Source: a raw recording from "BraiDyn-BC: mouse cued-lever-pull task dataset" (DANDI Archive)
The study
Water-restricted, head-fixed mice learned over 15 sessions to pull a lever with the right forelimb within 1 s of a tone and hold it for a water drop. The collection was made to relate cortex-wide activity to movement and to behaviour during learning.

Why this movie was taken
It is one excerpt of many, not chosen for what it shows: male mouse VG1-GC#60 (VGluT1-Cre::Ai162, 115 days old), awake, training day 5. GCaMP6s in excitatory neurons is imaged through the intact skull and reports population calcium, not single cells. Olfactory bulbs are at top, visual cortex at bottom, left hemisphere on the left. Left panel: blue-excited fluorescence, fixed contrast. Right panel: blue minus violet dF/F against each pixel's 25th percentile in this clip, -3.0% (black) to +22.2% (white), brighter = more active; some blood-flow signal remains on vessels. The clip runs 0 to 59.4 s, 199 frames about 0.3 s apart, each averaging 9 raw frames, so faster changes are blurred. No scale is recorded. Tones (0.2 s), each followed by a successful pull: 3.8, 27.0, 48.8 s; water: 4.3, 27.2, 49.0 s. Lever pulls also occur between tones; licks and body movement were logged.

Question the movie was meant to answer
Does activity across the dorsal cortex change around tones, lever pulls, licking and water, or at other times, and where?

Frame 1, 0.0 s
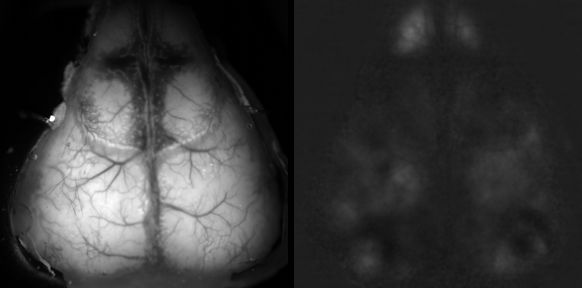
The excitatory neurons of the dorsal cortex and olfactory bulbs are being watched together here. When they fire, calcium enters through voltage-gated channels and GCaMP6s brightens, rising within a few hundred milliseconds and fading over a second or so. Each point therefore sums many cell bodies, dendrites and axons, weighted toward the upper layers. Frontal motor areas lie behind the bulbs, somatosensory areas behind and lateral to them, retrosplenial cortex along the posterior midline, and visual cortex at the back. In other work, forelimb pulls and licking engage motor and somatosensory areas, often in both hemispheres because callosal and thalamic loops link them. This clip tests whether tone, pull and water do so in a mouse still learning the task.

Now, 3.8 s before the first tone, most of the cortex is near its low baseline, with frontal motor areas and the midline quiet. The olfactory bulbs are the most active region, left more than right, probably because mitral and tufted cells are being driven by sniffing, though breathing was not given. Weak, patchy activity occupies parietal-somatosensory cortex and posterior visual areas on both sides, consistent with ongoing spontaneous or small-movement activity. Darker patches beside the visual foci could be lower activity or residual blood-flow signal.

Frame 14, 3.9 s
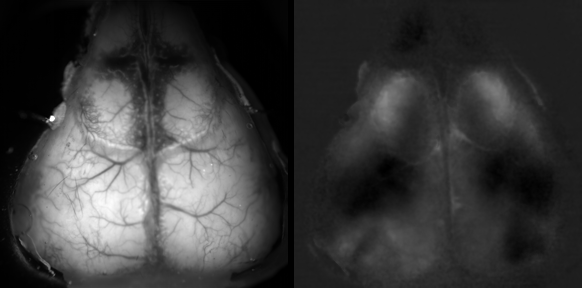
The cortex changes state just before and at the first tone, with activity shifting from the back of the brain to the front. After about 3 s of weak, shifting activity, including a brief bilateral retrosplenial rise, excitatory neurons in visual cortex fire strongly at 3.3 s, more on the left, with a weaker medial band. This precedes the tone, so the tone cannot be its cause; a spontaneous event, an arousal change or visual input is possible.

By 3.9 s, visual activity has largely faded and frontal motor areas are active on both sides, strongest anterolaterally. Their signal appears at 3.3 s and is already about 60% of this level at 3.6 s, so recruitment began before the tone. No pull is logged yet and body movement is below average, but lick contacts start at 4.0 s, before water. The foci lie roughly where tongue-jaw motor cortex is mapped, a region whose early activity contributes to preparatory jaw movements [PMC6859494], so preparing to lick probably contributes alongside the tone and pull.

Parietal-somatosensory cortex and the olfactory bulbs fall below baseline, reflecting either less firing or blood-flow residue. Sharp vessel edges near the midline also hint at blood-flow or brain-motion effects.

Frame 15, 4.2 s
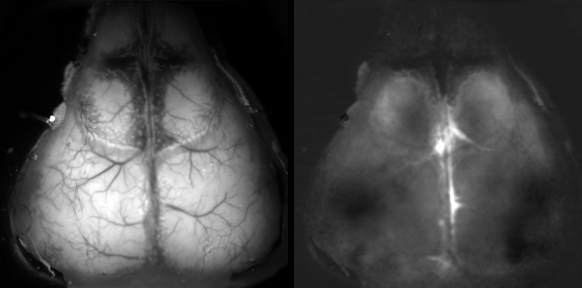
The largest change as the first pull begins is probably vascular or mechanical rather than neuronal; lever and water are both logged at 4.3 s, probably within this frame's averaging time. The superior sagittal sinus and the veins joining it brighten within about 0.3 s, sharply following vessel walls and branches, whereas cortical excitation should form broad patches. The sinus border brightens by about 70% in the uncorrected fluorescence, against about 10% in nearby cortex, and its dark band narrows, while cortical surface vessels barely shift. Swelling with blood should darken it, so the sinus is more likely squeezed, or the brain pressed toward the skull. In other work, intracranial pressure rises with movement and even just before it [PMC8802326]. This is not evidence of strong retrosplenial or medial motor firing.

Beneath this, frontal motor activity is still rising on both sides and spreading medially, so the anterolateral peaks stand out less. Parietal-somatosensory cortex swings from below baseline to about 4% above it, leaving smaller lateral dark patches. That could be excitation from forelimb movement, licking and touch, but a simultaneous vascular or motion effect may contribute. The remaining visual activity subsides, and the bulbs lose their dip.

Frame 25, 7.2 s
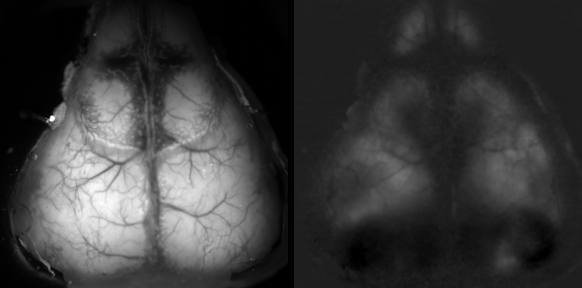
Within about half a second of water, excitation spreads from frontal motor areas into somatosensory cortex on both sides, then lingers there as the frontal signal fades. Somatosensory areas are already bright at 4.8 s. The more medial parietal-somatosensory field peaks near 5.7 s, slightly stronger on the left, over 1 s after water. The lever stays pulled until 5.9 s, lick contacts last until 6.1 s and body movement is well above average, so licking, holding and posture can all supply motor and touch input; the bilateral spread argues against a purely right-forelimb response. Veins cross these broad patches as dark lines, supporting a tissue source. The fall by 7.2 s follows the end of pulling and licking, and combines declining firing with slow GCaMP6s decay.

The bulbs brighten from 5.7 s, left first, and peak around 6.6–6.9 s, perhaps as sniffing resumes. Posterior visual cortex sinks below baseline, mainly on the left, from reduced firing or delayed blood-flow residue; a small right focus stands out there by 6.9 s. The sinus signal fades from 5.7 to about 6.5 s, around lever release, while somatosensory cortex stays active, supporting a separate vascular or mechanical origin.

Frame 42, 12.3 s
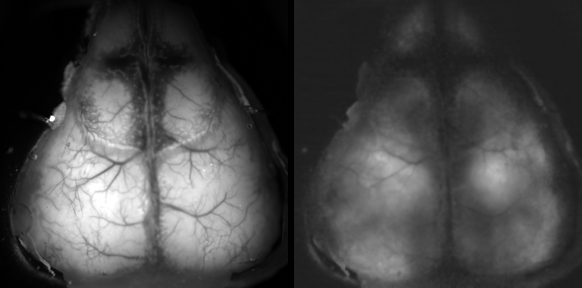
The cortex falls quiet, then an uncued pull brings a second widespread excitation with no tone or water nearby. Somatosensory activity holds until about 8.1 s, during two brief pulls at 7.4 and 7.8 s, including a narrow band along the front edge of left visual cortex, then collapses by 9.0 s. Most of the cortex, and later the bulbs, stays near baseline through 10.5 s. Visual cortex remains below baseline, apart from a weak right focus; reduced firing or lingering blood-flow residue could explain this.

At 11.4 s the sinus and its tributaries brighten again as both somatosensory areas rise, around an uncued pull logged at 11.5–12.1 s with one lick contact. By 12.3 s the veins are dark while somatosensory neurons fire strongly, with a compact peak on the right. Visual cortex rebounds, the bulbs recover, and frontal motor areas rise only modestly. The same vein-then-somatosensory order followed the first pull, so movement drives both more plausibly than reward does, and the earlier somatosensory spread was not specific to water.

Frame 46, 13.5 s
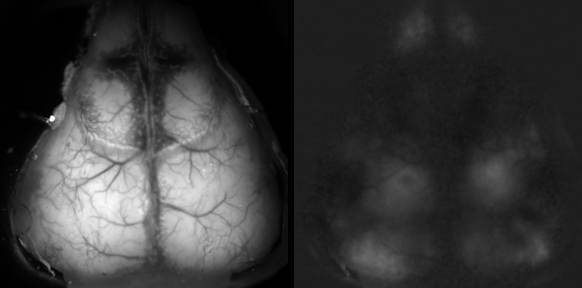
The second widespread excitation ends after the uncued pull is released at 12.1 s, and most cortical populations stop firing together. From 12.6 s, frontal motor and lateral somatosensory areas lose their signal, reaching baseline or just below by 13.5 s. That fall over about 1 s is fast enough to suggest that firing dropped abruptly and GCaMP6s is simply clearing calcium, perhaps with delayed blood-flow residue deepening it, especially in the dark left lateral patch.

The decline is uneven. On the left, the anterolateral somatosensory peak fades sooner than the field medial and posterior to it, leaving roughly matched medial parietal-somatosensory foci, stronger on the right. Their neurons were probably driven harder or fired longer, perhaps by trunk or hindlimb input from posture that outlasts the pull. A small dark centre within the left focus may be vascular.

Posterior visual cortex, mainly left, stays above baseline, unlike after the first pull, and the bulbs outlast frontal cortex, consistent with separate inputs such as vision and sniffing.

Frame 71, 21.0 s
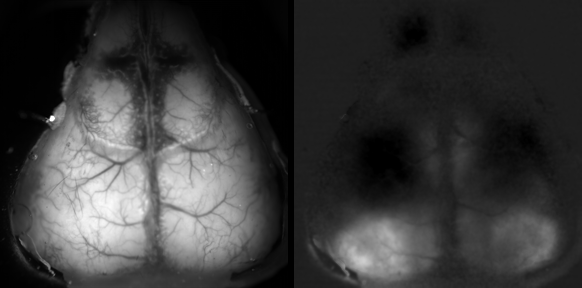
Visual cortex now fires in three strong bilateral bursts, about 12, 10 and 6 s before the next tone, while somatosensory cortex and the bulbs stay mostly quiet. Visual neurons are active at 15.0–15.3 s, more on the left; at 17.4 s, more on the right; and from 20.7 to 21.0 s, more on the left again. Narrow retrosplenial bands beside the midline join the last two bursts, when the bulbs and parietal-somatosensory cortex sit below baseline.

Brief uncued pulls at 15.1 and 19.1–19.3 s are each followed within about half a second by a weak bilateral somatosensory rise of 3–4%, with no sinus brightening, so small forelimb movements engage this cortex too. Body movement is otherwise below average, fitting a quiet animal. The bursts resemble that at 3.3 s and make a recurring internal or visually driven state more likely there than preparation specific to the tone. The somatosensory dips may also contain blood-flow residue.

At 18.6 s right visual activity survives only as a ring. Surrounding visual areas may stay active longer than the centre, or delayed blood flow may darken the core.

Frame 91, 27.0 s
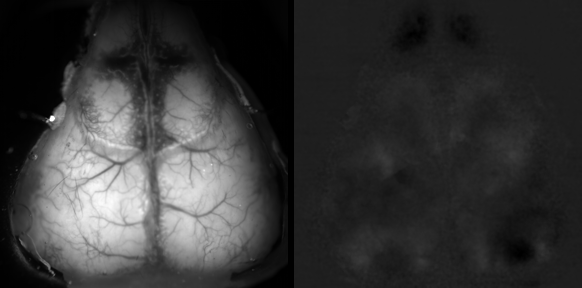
Visual cortex bursts twice more, and anterolateral frontal motor neurons fire on both sides from 23.7 to 25.8 s, ending about 1 s before the second tone, so that activity needs no cue. The preceding visual burst shrinks by 21.9 s to a left lateral focus and a right ring, then both visual cortices fire strongly at 22.2–22.5 s, near a brief uncued pull at 22.4 s. Weak parietal-somatosensory activity follows at 22.8–23.1 s, strongest on the right.

The frontal activity swells at 23.7 and again at 25.5 s, much as at 3.9 s, while lateral somatosensory cortex and the bulbs sit below baseline. No pull or lick is logged then, and body movement is only 0.3 of the session average from 24 to 26 s. Planning, jaw or tongue movements that miss the spout, or a spontaneous event could drive it. Visual cortex rekindles at 24.9–25.5 s alongside narrow retrosplenial bands, then fades unevenly, lasting about half a second longer on the left.

At 27.0 s, as the tone sounds, cortex is nearly quiet, with faint bilateral somatosensory foci and a right visual dip, perhaps blood-flow residue. The pull is logged at 27.1 s, an unusually short delay for a response to a tone, so the movement may already have been starting.

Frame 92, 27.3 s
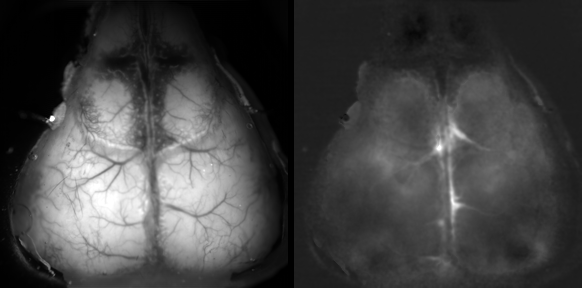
The second pull brings back the sinus response of the first, with only a modest cortical rise beneath it. Within one frame the superior sagittal sinus and the veins entering it brighten sharply, most where they join, while the neighbouring retrosplenial and medial motor tissue changes far less. The sinus border gains nearly 50% in uncorrected fluorescence, against about 11% in nearby cortex. Effort probably raised pressure in the head and squeezed the sinus, or pressed the brain toward the skull. Both sinus borders brighten and surface vessels hold their place, so a sideways shift does not explain it. Non-neural tissue on the skull's left edge also brightens by about 5%, from scattered light or slight motion.

Somatosensory areas on both sides strengthen from their faint foci at 27.0 s, and frontal motor areas rise more diffusely. This probably includes the first calcium from pull-related firing, but such a uniform lift may be partly mechanical or scattered light. With water only 0.1 s earlier, reward can have contributed little yet, though licking is logged from 27.1 s.

The bulbs stay below baseline, and the right visual core stays dark within its brighter rim, so the excitation is not brain-wide.

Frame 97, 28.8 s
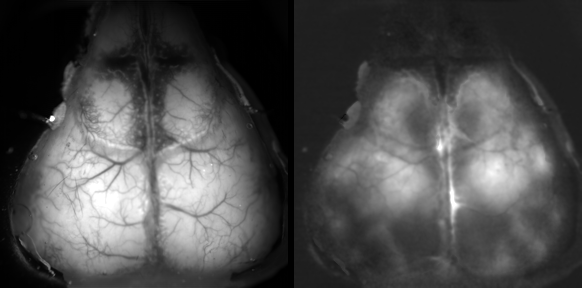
The second pull now produces a clear somatosensory response that starts on the left, opposite the pulling forelimb, before becoming bilateral. At 27.6 s, a compact left focus, probably near forelimb cortex, reaches about 14% while its right counterpart reaches 10%, fitting touch and limb-position input from the pull. Callosal spread, the other limbs, posture or licking could then recruit the right side, whose medial field catches up by about 27.9 s and is stronger at 28.8 s, with a separate lateral focus that may be orofacial. Growth continues more than 1 s after water because the mouse is still pulling and licking, and body movement is well above average.

Lateral frontal motor neurons join from 27.6 s and stay active, while darker medial frontal patches persist. Posterior visual cortex stays low except for uneven bands, and the bulbs recover only to baseline.

The sinus stays bright while the lever is held, easing a little by 28.5 s and recovering at 28.8 s, perhaps from renewed effort. Dark veins crossing the somatosensory fields again favour a tissue source there.

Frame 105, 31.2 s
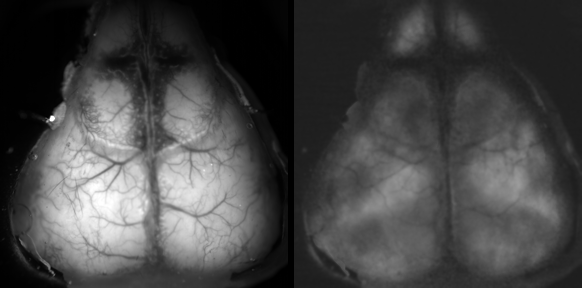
The second response ends as the lever is released at 30.0 s, handing off from somatosensory cortex to the visual border and the bulbs. Excitation in the medial parietal-somatosensory fields peaks at about 29.1–30.0 s, stronger on the right, over 2 s after water. The lever was held for nearly 3 s and licking lasted until 29.6 s, so sustained forelimb, trunk and licking input can all explain this long peak. The sinus signal falls by a third at 30.0 s and by half at 30.3 s while these neurons stay bright, again separating vein from tissue. Frontal motor and somatosensory signals then fall together through 30.9 s, as firing drops and GCaMP6s clears calcium.

As they fall, a narrow band along the front edge of visual cortex stands out on both sides from 30.3 s, clearest on the left, resembling the one at 8.1 s. It probably includes posterior parietal and anterior higher visual areas, perhaps with posterior whisker cortex. Visual cortex behind it lifts from its low level by 30.9 s. The bulbs rise from 30.0 s, left more strongly, as after the first reward, probably with renewed sniffing. In other work sniffing and whisking are coupled, which could link bulbs and band, but neither behaviour is shown.

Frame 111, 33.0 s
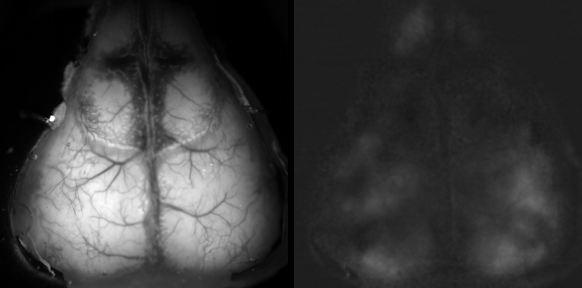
Excitation left over from the second response now drains away, while posterior visual cortex switches on as a separate source. The medial parietal-somatosensory fields and the band along the visual border fade steadily over about 1.5 s, consistent with firing having dropped and GCaMP6s clearing calcium. Frontal motor areas reach baseline by about 32.7 s. On the right, the remaining signal lies laterally, probably in posterior whisker or adjoining cortex, whose neurons fired longer than those near the midline.

Posterior visual neurons brighten first on the left at 31.5 s, then on the right by 32.1 s, as the rest of cortex declines, so they are not simply sharing a global signal. This resembles the earlier visual bursts but is weaker and overlaps residual somatosensory activity, so the alternation is not strict. The right focus again curves around a darker patch, perhaps delayed blood flow or uneven recruitment.

The bulbs stay active until about 32.4 s, then fall, right before left, perhaps as sniffing subsides.

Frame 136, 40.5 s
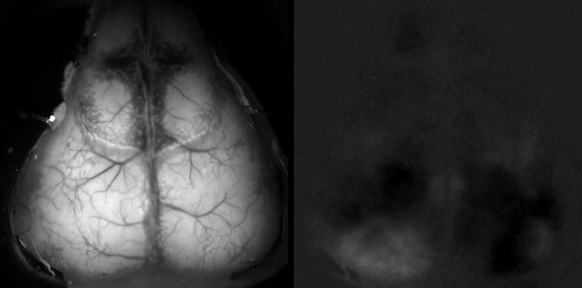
A third widespread somatosensory excitation accompanies uncued pulls, without tone, water or licking, and activity then shifts to visual cortex. As a brief pull is logged at 34.6 s, the sinus brightens modestly and parietal-somatosensory neurons rise on both sides, peaking near 8% at 34.8 s. A second brief pull at 35.7–35.9 s helps hold them until about 36.3 s. The bulbs regain strength, left more than right, perhaps with sniffing, posterior visual cortex falls below baseline by 35.7 s, and frontal motor areas rise only weakly. By 36.6 s somatosensory firing is declining, but the bulbs and a right visual focus remain active.

Visual cortex bursts on both sides at 37.8 s with the bulbs near baseline, just before a brief pull at 38.1 s. The pull brings a faint cortex-wide lift with one sharp bright sinus border, probably pressure or brain motion, then a weak bilateral somatosensory rise.

The visual bursts then come separately: the signal sinks by 39.0 s, returns mainly on the left at 39.6 s, drops below baseline at 40.2 s and begins to recover on the left at 40.5 s, while the right core goes dark inside a lateral rim. Since left visual cortex was at least as active, delayed blood flow alone explains this asymmetry poorly. Faint paired retrosplenial foci appear between dark parietal-somatosensory patches, as in earlier visual episodes.

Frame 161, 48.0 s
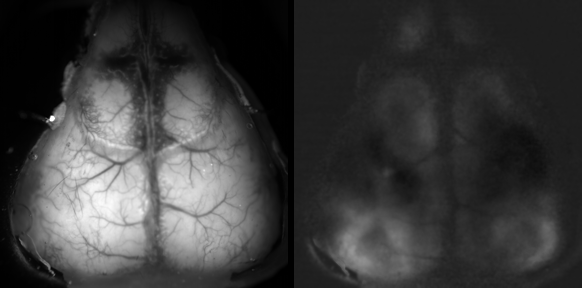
Visual and, weakly, frontal motor populations are active together 0.8 s before the third tone while somatosensory cortex is low, so the cue cannot have caused this state. It ends a run of visual bursts. The strongest, at 40.8–41.1 s, is largest on the left and surrounds a brief pull at 41.1 s; a bilateral parietal-somatosensory rise of about 4% follows and is gone by 42.3 s. Another brief pull, at 43.9 s, precedes a similar weak rise at 44.1 s that lasts longer on the right, beside a right visual focus.

At 45.0–45.6 s, excitation spans visual cortex and narrow retrosplenial and medial motor bands on both sides. Left visual cortex fires alone at 46.5–46.8 s, falls to baseline by 47.1 s, then both sides fire at 47.7–48.0 s. Their dimmer cores could reflect delayed blood flow after the earlier activation, or stronger firing in surrounding visual areas. Frontal motor areas join at 47.7–48.0 s, most clearly along the left medial side, but reach only about 3%, less than before the first two tones. Preparation and a recurring quiet-wakeful state remain indistinguishable.

The bulbs are weakly active with visual cortex at 45.6 and 48.0 s, unlike in most earlier bursts, so visual activity does not exclude sniffing.

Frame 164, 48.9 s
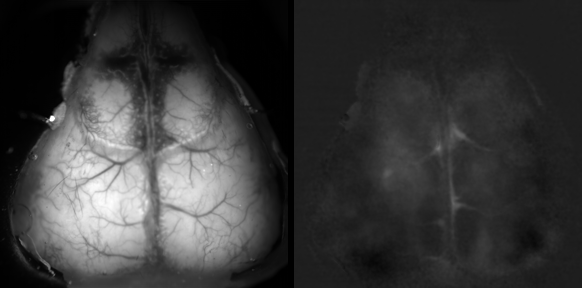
The visual-frontal state collapses before the third tone, so the cue did not end it; the pull then brings back the sinus response seen with the first two. Visual, frontal and bulb signals fall sharply by 48.3 s, and by 48.6 s most of the cortex is near or below baseline. A drop this fast for GCaMP6s suggests that firing stopped abruptly, with delayed blood flow or early movement perhaps deepening it. The right visual core darkens first within its rim, and by 48.9 s both visual cores are dark.

At 48.9 s the sinus and its tributaries brighten within one frame, probably from effort-related pressure or brain motion. Pulling and licking are both logged at 48.9 s, only 0.1 s after the tone, so the movement may have begun before the tone could trigger it. Left parietal-somatosensory and adjoining motor tissue is brighter than the right, but it was already higher at 48.6 s and both sides gain about equally, so this is not yet a left-first response to the forelimb. A compact left spot inside the glow was likewise present at 48.0 s and may be vascular.

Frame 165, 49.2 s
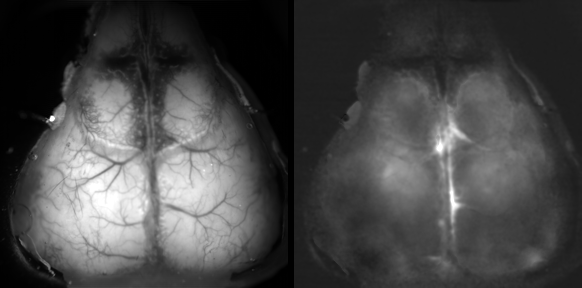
The third pull now lifts both hemispheres, with the veins still changing most and somatosensory cortex responding beneath them. The sinus and its tributary mouths brighten much further within 0.3 s, the sinus border by about 55% in uncorrected fluorescence against 12–13% in nearby cortex. Its right border gains more than its left, but neither darkens and surface vessels stay in place, so a squeezed sinus or brain pressed toward the skull fits better than a sideways shift. Non-neural material at the left skull edge also brightens, so part of the cortex-wide lift is probably scattered light or mechanical.

What stands above that lift is more likely neuronal: parietal-somatosensory fields on both sides. The left is brighter, but it started higher and the two sides have risen by nearly the same amount, so both hemispheres are being recruited together. Bilateral posture, licking or callosal exchange could add to right-forelimb input. Frontal motor neurons rise around darker medial patches, and the bulbs recover slightly. Left visual cortex stays low; a small right posterolateral focus is new. Water came only 0.2 s ago, so reward can have added little yet, but licking is already under way.

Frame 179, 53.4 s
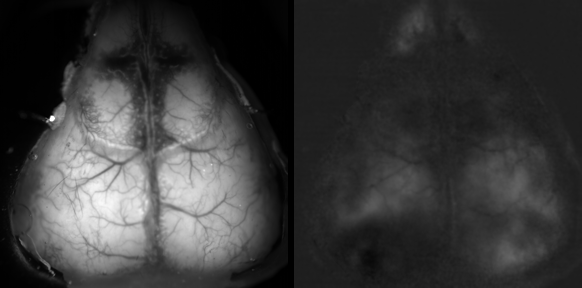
The third pull, held until 51.1 s, produces a somatosensory response as strong as the second's, and the leading hemisphere changes during it. By 49.8 s neurons near left forelimb cortex lead, at about 17% against 12% on the right, opposite the pulling forelimb. By 50.1–50.4 s the right field matches or exceeds the left. At 50.7 s a left peak that has moved medially and backward, probably toward hindlimb or trunk cortex, overtakes it and saturates the display. With body movement over three times average, pull-related input probably gives way to posture or wider body movement, with licking, logged until 50.9 s, perhaps driving the separate right lateral focus. Frontal motor neurons stay strongly active through 51.0 s.

The sinus signal more than halves at 49.5 s while cortex keeps brightening, recovers, then fades from 51.3 s, after lever release, to a mostly dark sinus by 52.5 s, again separating vein from tissue. As frontal and somatosensory firing then drops and GCaMP6s clears calcium, the band along the front of visual cortex stands out and the bulbs rise from 51.0 s, left first. This sequence resembles the second reward's.

At 53.4 s right visual cortex is active while the left stays below baseline, through weaker firing or delayed blood flow after its earlier activation.

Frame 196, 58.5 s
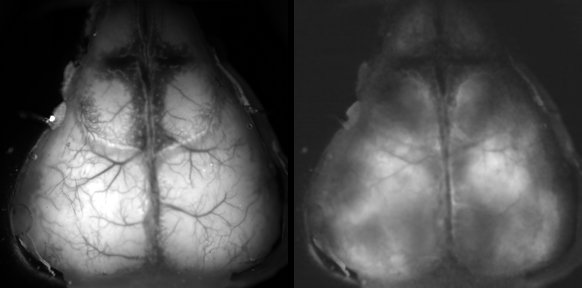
A widespread excitation builds without tone, water or licking as the mouse makes repeated brief pulls, and ends by engaging visual cortex too. At 54.3 s most cortex is near baseline, with small visual foci now on both sides. Parietal-somatosensory neurons rise bilaterally at 55.2 s, with a pull logged at 54.9–55.2 s, and the bulbs peak at about 55.8 s, left first and stronger, perhaps with renewed sniffing. Somatosensory firing steps up again after pulls at 56.1–56.2 and 57.3 s while the bulbs and visual foci fade, so repeated forelimb and body movement sustain it rather than one pull.

By 58.5 s, during another pull, somatosensory fields are much brighter, joined by visual cortex, mostly around dimmer cores, and by medial frontal bands. Body movement from 58 s is the highest in the clip, so stronger movement with arousal probably recruits them. Skull-edge material also brightens and sharp borders flank the dark sinus, so part of the lift may be scattered light or mechanical. Visual and somatosensory areas active together, as at 12.3 s, show that their opposition is only a tendency.

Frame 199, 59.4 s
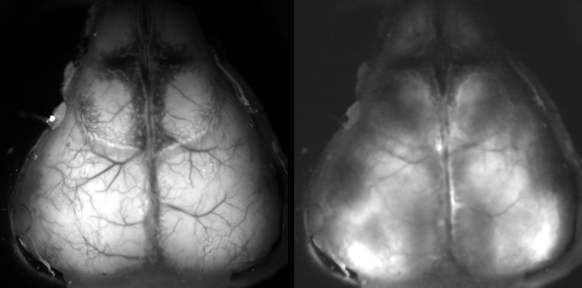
Visual cortex overtakes somatosensory cortex as this uncued excitation continues to the end of the clip. Posterolateral visual neurons brighten first on the left at 58.8 s, and the right approaches that level only by 59.4 s, while both parietal-somatosensory fields dim slightly through 59.1 s, after the pull at 58.3–58.5 s. Firing there is probably easing as GCaMP6s clears calcium. No tone or water is near, and body movement is at its highest in the clip, so arousal with vigorous movement, or new visual input, could drive the visual neurons. The left visual core stays dimmer than its surround, as in earlier bursts. The bulbs brighten briefly at 58.8 s, perhaps with sniffing.

At 59.4 s the right border of the sinus, a vein entrance there and a spot left of the midline brighten sharply within one frame, while the sinus centre stays dark. Another uncued pull is logged at 59.2–59.4 s, so effort-related pressure or brain motion is the likely cause, as with the rewarded pulls. It may also inflate the simultaneous lift in medial frontal and somatosensory cortex, so renewed firing there remains uncertain.

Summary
Excitatory neurons across this cortex switch between shared states, and GCaMP6s reports their summed firing with about a second of lag. Visual neurons fired in recurring, mostly bilateral bursts (3.3, 15.0, 17.4, 21.0, 22.5, 25.2, 37.8, 39.6, 40.8, 45.0–45.3, 46.5, 47.7–48.0 s), usually while somatosensory cortex was low. Anterolateral frontal motor areas were active at 3.3–3.9 and 23.7–25.8 s, and frontal areas weakly at 47.7–48.0 s, starting before each tone.

Each rewarded pull came with brightening of the superior sagittal sinus (4.2, 27.3, 48.9–49.2 s), probably because it was squeezed or the brain pressed toward the skull. Frontal and somatosensory excitation lasted as long as pulling and licking and then decayed (4.8–8.1, 27.6–30.9, 49.5–52.5 s). As it declined, the bulbs brightened, and a band along the front of visual cortex stood out.

Uncued pulls brought similar somatosensory excitation without water at 11.4–13.5, 34.5–36.3 and 55.2–59.4 s, and weak rises of 3–5% after very brief pulls (15.1, 19.1, 22.4, 38.1, 41.1, 43.9 s). The last large one also recruited visual cortex strongly by 59.4 s.

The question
Largely answered for movement, not for tone or water. Bilateral somatosensory activity rises with rewarded and most uncued pulls, and its size follows logged body movement across the clip (correlation 0.84 in 2 s bins); frontal motor activity rises mainly with long, vigorous pulls. A left forelimb-area lead, opposite the pulling limb, is clear at 27.6 and 49.8 s and slight at 4.8 s. Visual bursts follow body movement much less (0.37), and bulb activity tends to trail it.

Tone, pull and water fall within half a second, and the second and third pulls are logged only 0.1 s after the tone, too close for GCaMP6s and 0.3 s frames to separate. No tone-specific response is evident. Uncued pulls show that much of the response needs no reward, but licking and pulling overlap on every rewarded trial. Three rewarded trials, sinus brightening and residual blood flow limit the answer further.

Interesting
1. Visual bursts and frontal activity preceded all three tones, at varying leads, and several bursts also fell at or just before brief uncued pulls (15.0, 21.0, 22.5, 37.8, 40.8 s). They could mark a quiet-wakeful state from which small movements start, or coincidence. Confidence is low: other bursts had no pull. In other mice, cortex-wide activity predicts self-initiated pulls seconds ahead, visual areas least early [PMC9671502]. Test: compare activity before pulls, misses and matched rest across many trials, with pupil tracking and darkness.

2. The second and third pulls first drove the left forelimb area, then both sides, and the strongest left activity moved medially and backward. Forelimb input may give way to trunk or hindlimb input. On training day 2 in this mouse, the left field responded more in 8 of 10 pulls. Confidence is moderate for the sequence, low for the cause. Test: register to a touch-mapped atlas, align to lever and video traces, and silence left forelimb cortex.

3. The sinus brightened at every rewarded pull and at the larger uncued ones (11.4, 34.5, 59.4 s), by up to 75% in uncorrected fluorescence, with a time course different from tissue. It also brightened with pulls in a resting recording of this mouse without licks or water, so reward is not needed. Confidence is high that it is not local firing, moderate that it reflects pressure or compression, since swelling should darken it. Test: examine the violet channel, measure axial brain displacement and intracranial pressure, record abdominal EMG, and repeat in GFP mice.

